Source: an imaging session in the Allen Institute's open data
# Somatostatin cells that wait for an image to repeat

Many neurons in visual cortex answer a new picture strongly and tire as it repeats. Near the surface of this mouse's primary visual cortex, six of fifteen somatostatin interneurons did the reverse with a favourite image. Each answered its first flash weakly or not at all and became more active when that image came again. Two went on gaining strength for several seconds. Just as often, cells in the same patch answered an image at once and then faded, so the source of inhibition probably shifted from some cells to others over a few seconds.

The same small population also divided up the half second of grey between pictures. While the mouse sat still, seven cells gave a second, closely timed peak well after each image had gone. When it moved, that peak was lost, and two other cells filled the gap with steep ramps. Which somatostatin cell was active depended on the picture, on how long it had been repeating, and on what the animal was doing.

## The cells and the experiment

Somatostatin (Sst) interneurons collect excitation from nearby pyramidal cells and inhibit their dendrites. They also inhibit other interneurons, and they are themselves inhibited by VIP interneurons, which are active during arousal. These connections, known from other work, let Sst cells regulate how much influence dendritic input has on cortical output.

A six-month-old female mouse, head-fixed on a disc, watched eight natural images without reward. Each flash lasted 250 ms and was followed by 500 ms of grey. One image repeated for a series of typically 12 flashes before another replaced it, and about 4% of flashes were omitted. The records do not say how familiar the images were.

The cells expressed the calcium indicator GCaMP8s and were imaged 43 times a second, fast enough to separate events within a single flash cycle. This account covers 15 cell bodies, chosen by size and recording stability, at a nominal depth of 80 µm, around the top of layer 2. A second plane at 375 µm was too dim to interpret. The 55 stable minutes contained 4,229 flashes, 326 image changes and 187 omissions.

Activity is given as ΔF/F, the percentage by which a cell's fluorescence exceeds its resting level once local background is removed. Differences are in percentage points. About half the cells were dim, and noise lifts their values above zero, so the numbers compare conditions within a cell better than they compare one cell with another.

## Six cells build up as their best image repeats

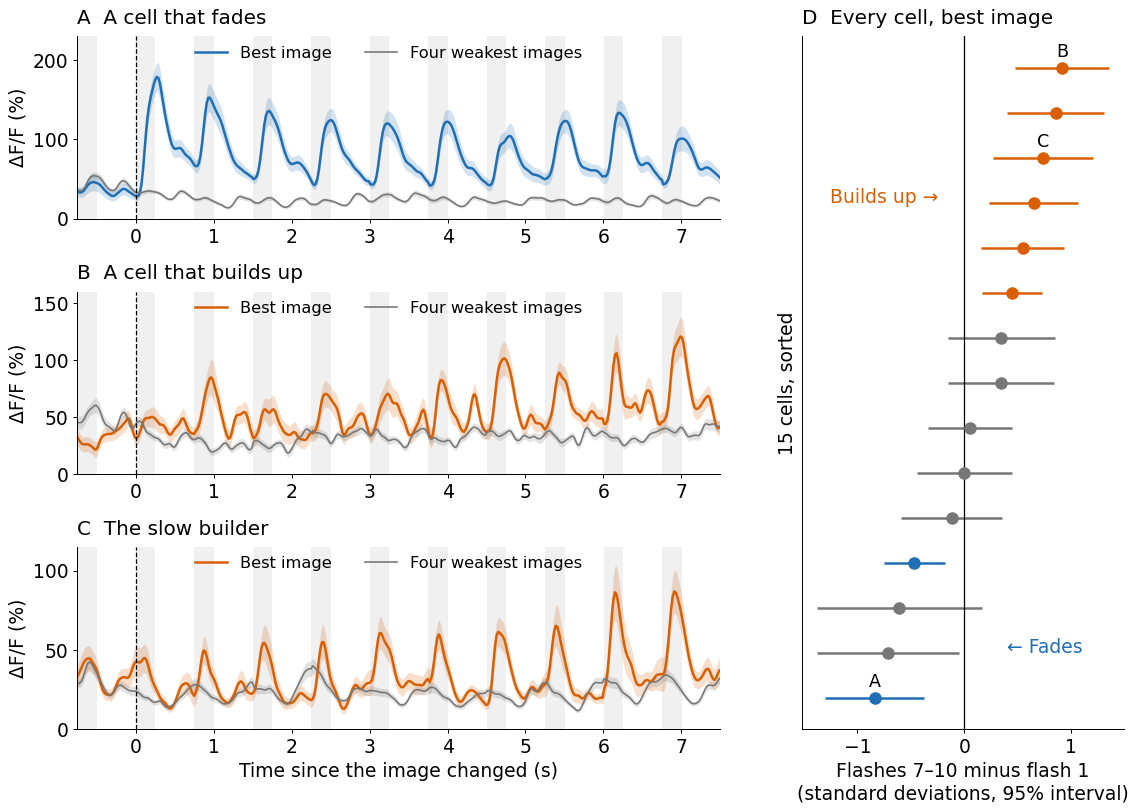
In the figure, grey bars mark flashes and coloured points mark cells that changed reliably. Between the first flash of the best image and flashes seven to ten, six cells grew more active and two grew less active, with a third fading cell just short of significance. Each comparison rests on about 40 series. The fading cell in panel A fell from 155% to 107%. The cell in panel B rose from 48% to 91%. Four of the six builders gained activity during the flash, and two gained it in the grey gap afterwards.

Building was not more common than fading, however. A cell's best image is judged here over all flashes, most of which are repeats, and that favours builders. With the image that drove it best on the first flash, four cells faded and at most one built up. Among all 120 pairings of cell and image, 8 grew reliably, in the same six cells, and 12 faded, in five cells.

Four builders made most of their gain within the first few flashes. The other two kept climbing, by a further 20 points or so between flashes two to four and flashes seven to ten. One is the cell in panel B. The other, the slow builder in panel C, reached 31% on the first flash and 58% on flashes seven to ten, about six seconds after the change. It averaged 76% on flashes eleven to fifteen, but that last step was within the noise.

Lingering calcium cannot explain these two cases, because each flash itself produced a larger jump. That jump grew from 9 to 50 points in the cell in panel B, and from no rise at all to 35 points in the slow builder. Nor were the cells simply recovering from the surprise of a change: with their four weakest images, five did not build up and the slow builder gained only 5 points. Growth remained when the mouse was motionless, although it was about 40% smaller in two cells, and it was absent from the surrounding tissue. Across cells, the effect in one half of the session predicted the effect in the other (correlation 0.8). The exact count is less firm. One builder liked three images equally and grew reliably with only one, and averaging over the whole flash cycle leaves four reliable builders.

Both directions have precedents. During a sustained high-contrast stimulus, 68% of Sst cells in this area weakened and 32% strengthened (Heintz et al., 2022). In layer 4, Sst cells become more active to a grating made familiar over days (Hayden et al., 2021). The present cells show strengthening that is tied to particular natural images and bridges repeated blank intervals.

The obvious candidate mechanism is the excitatory synapse onto Sst cells, which is known to strengthen with repeated use. That facilitation is usually described over fractions of a second, however, and fits a climb of several seconds poorly. An alternative is that a new image recruits strong inhibition onto these cells, and that their excitation emerges as this inhibition adapts. The recording cannot separate the two.

## A change of image resets some cells

If the slow builder merely became more excitable with use, its gain should carry over to another image that also drives it. It did not. On 36 switches among its three effective images, activity dropped from 48% on the last flash of the old image to 24% on the first flash of the new one. It had to start again. The other builders gave no clear answer.

The two fading cells showed the mirror image. A switch between two effective images restored them, from 96% to 145% in one and from 108% to 144% in the other. A brief rest did less. After one omitted flash, the cell in panel A showed no measurable recovery (99% before and 96% after, with a standard error of 13 points). The other also reached the same level as before, although from a lower start, so that its jump grew from 31 to 47 points. The memory of recent flashes therefore probably lies less in the Sst cell's own excitability than in its inputs, either those that carry each image or a wider network that reacts to any change.

Building and fading may not even be fixed properties of a cell. The cell in panel B, which built up to its best image, declined from 78% to 51% with another. That is a single observation among many pairings, but three of the six builders also grew with the same image, which hints that the picture matters. The picture is not the whole explanation either: one image made one cell double its activity while another cell lost a fifth of its own.

Taken over all images, a change raised the response in five cells and lowered it in two. The population mean moved only from 42% to 47%, concealing most of this exchange.

## Neighbours prefer different pictures

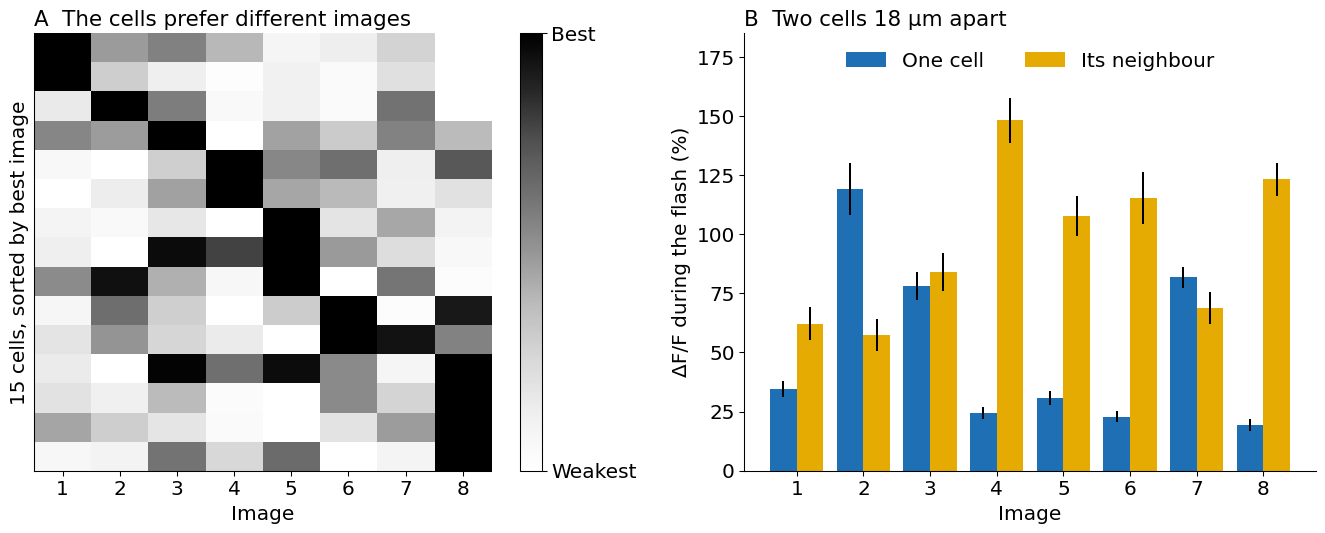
All 15 cells distinguished the images. Image identity accounted for a median 21% of the variation in a cell's activity from one series to the next, against 2% with shuffled labels. Preferences held between the two halves of the session (median correlation 0.85). Most flash-driven cells reached half their peak about 80 to 130 ms after their best image appeared.

The cells shared almost no common preference. Seven of the eight images were the best image of at least one cell, and the preferences of two cells were on average uncorrelated (−0.03). The two fading cells sat side by side, their centres 18 µm apart, yet had nearly opposite tastes (−0.74). Across the field, distance did not predict similarity.

A single flash could be identified from the 15 cells on 47% of held-out trials, where chance is 12.5% and the surrounding tissue gave 20%. Accuracy was about 45% on both the first and the tenth flash, but the contributors changed. The six builders alone gave 17% on the first flash and 22 to 29% on later ones.

Sst cells are often pictured as averaging the activity around them. If these cells all sampled the same local pool, neighbours should agree. They more likely draw on different sets of excitatory cells, although differences in receptive field position, which was not mapped, could contribute.

## A second peak follows each image while the mouse is still

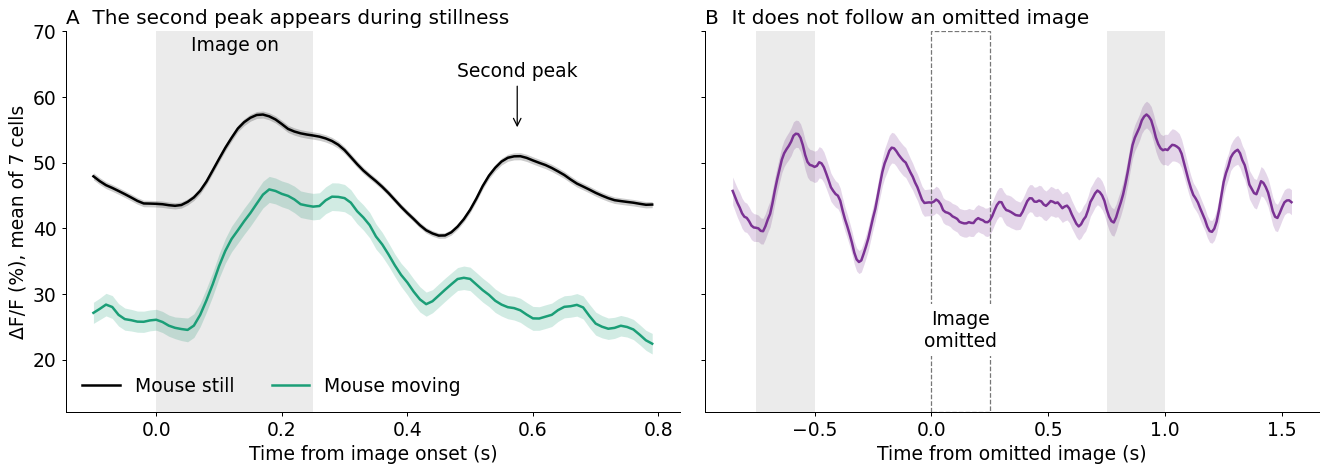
Seven cells, builders and fading cells among them, responded twice in each cycle. After the flash their activity sank to a trough at 450 to 500 ms, climbed to a second peak, and fell again before the next image. Despite their different preferences, all seven peaked between 560 and 590 ms after image onset, about a third of a second after the screen had returned to grey. That is late for a direct response to the image disappearing, given how quickly they answered its arrival.

The climb from trough to second peak averaged 10 points, as large as the initial response averaged over all images. It followed all eight images and did not need an initial response. The fading cell in the first figure showed no rise at the onset of its four weakest images, yet gave a 13-point late rise after them. The peak did need a picture: at the matching time after an omitted flash, the change was −1 ± 2 points. The surrounding tissue changed by less than 2 points.

Movement removed the peak. Over the same interval, activity fell by 4 points when the mouse was moving, leaving only a small, earlier bump. Even slight movements of the disc cut the rise to 2 points.

Shared timing across differently tuned cells suggests a network event, perhaps a rebound of cortical or thalamic excitation after the dip that follows each flash. Familiar stimuli can trigger oscillations near 5 Hz in mouse visual cortex (Gao et al., 2021), and this peak could be a relative. The match is imperfect. Those oscillations weaken but persist during movement, and here no clear train of further peaks appeared when an omission left room for one.

## Two cells are active between the pictures

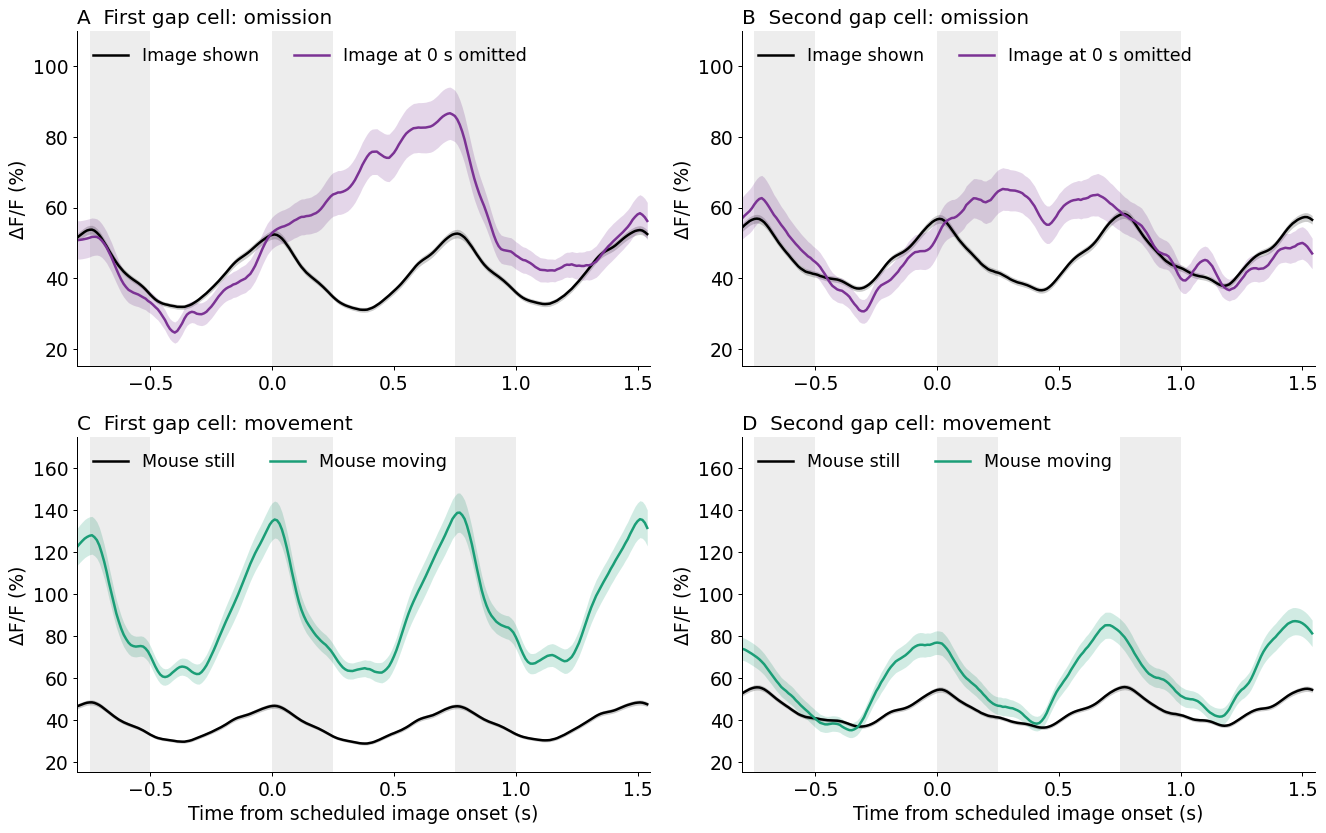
The two most unusual cells ran in antiphase to the rest. Each flash pushed them down, by about 20 points from crest to trough, and they climbed through the grey until the next image cut them off. The second of them was also one of the builders. These gap cells lay 380 µm apart, but their trial-to-trial fluctuations were the most closely linked of all 105 pairs (correlation 0.28, against a mean of 0.06).

When a flash was omitted, the first gap cell kept climbing. It went from 28% at its trough to 54% when the image was due, and on to 85% before the next one arrived. The second levelled off near 60%. Both exceeded their level of about 37% during the long grey screen before the images began, so the ramp seems to be more than a return to rest. Across the population, omissions raised activity in four cells and lowered it in four. The slow builder was among those that rose.

Little here suggests that the gap cells detect a broken expectation. Neither ramp steepened when the image failed to appear; the first cell's slope was 79 points per second before that moment and 52 after. The level it reached also depended on which picture had just been shown, ranging from 39% to 159%. An after-effect of the last image, continuing until the next interrupts it, is enough to explain both observations.

Ramping between images and through omissions is the known signature of VIP cells viewing familiar images in the rewarded version of this protocol (Garrett et al., 2020). Finding it in the Sst population is surprising, since the two classes inhibit each other and are expected to alternate. These two may belong to an Sst subtype that escapes VIP inhibition and shares the VIP cells' drive. They could also be mislabelled. This mouse line does label some other interneurons, although the documented ones are fast-spiking parvalbumin cells, about 2 to 3% of labelled cells in the upper layers of this area (Hu et al., 2013). The gap cells' molecular identity was not available.

## Movement changes which cells fill the gaps

The mouse moved faster than 2 cm/s during only 4% of flash cycles, in 23 short bouts that averaged 5 cm/s and included back-and-forth shuffling. Compared at the same image and stage of repetition, movement lowered mean activity in eight cells, raised it in four and left three unchanged. All twelve effects had the same sign in both halves of the session.

The first gap cell gained most, about 50 points overall. Its ramp grew from 17 to 70 points, and that of the second gap cell from 18 to 46. The seven cells with a second peak mostly went the other way. Their level just before each flash dropped from 45% to 26%, while the jump evoked by the flash grew from 10 to 17 points. Movement thus made them quieter between pictures and more sharply locked to the pictures themselves.

The two adjacent fading cells disagreed again. One gained 15 points overall. Its neighbour, which was tonically active during stillness, lost 41, even though its flash-evoked jump grew from 23 to 37 points. Background fluorescence around the cells typically changed by about 2 points. That is far too little to explain these effects, although the three smallest decreases, of 5 to 8 points, could be partly optical.

Published work describes both suppression and excitation of Sst cells by running. During visual stimulation they are generally excited (Pakan et al., 2016), so the frequent suppression here is unexpected, though brief shuffles may differ from sustained running. Subtypes also differ: putative Martinotti cells favour running, whereas another Sst type favours quiet, synchronized states (Bugeon et al., 2022). A plausible reading is that arousal removes background drive from many of these cells, through VIP inhibition or the loss of synchronized network activity, while strengthening their visual input. A minority may be excited directly by acetylcholine. Neither pathway was measured.

## How far the picture holds

These are 15 cells in one mouse, so the fractions describe this patch of cortex only. Pupil size and gaze were unavailable, and arousal without movement could contribute to the repetition effects. Calcium is also an indirect measure of firing, and the inhibition these cells delivered was not recorded. The cells carried the light-gated channel ChRmine as well; no stimulating pulses were logged, but the imaging laser may have excited them somewhat.

One artefact deserves mention. A small bright speck with no flash response dimmed by a few percent about a second after image changes, perhaps because blood vessels shifted or shaded the tissue. Its slow fluctuations were shared with many cells. Removing them halved the average correlation between cells, and the pair correlations quoted for the gap cells are those that remain. The six builders, the image preferences, the omission effects and the movement effects all survived that removal.

What the session shows is that Sst cells within a few hundred micrometres are most active at different moments: some at the arrival of an image, some once it persists, and some in the pauses, with several playing more than one part. It is a guess that the builders help silence pyramidal responses to a picture that has stopped being news. If they do, suppressing them should spare the first response to an image and weaken adaptation to its repeats.

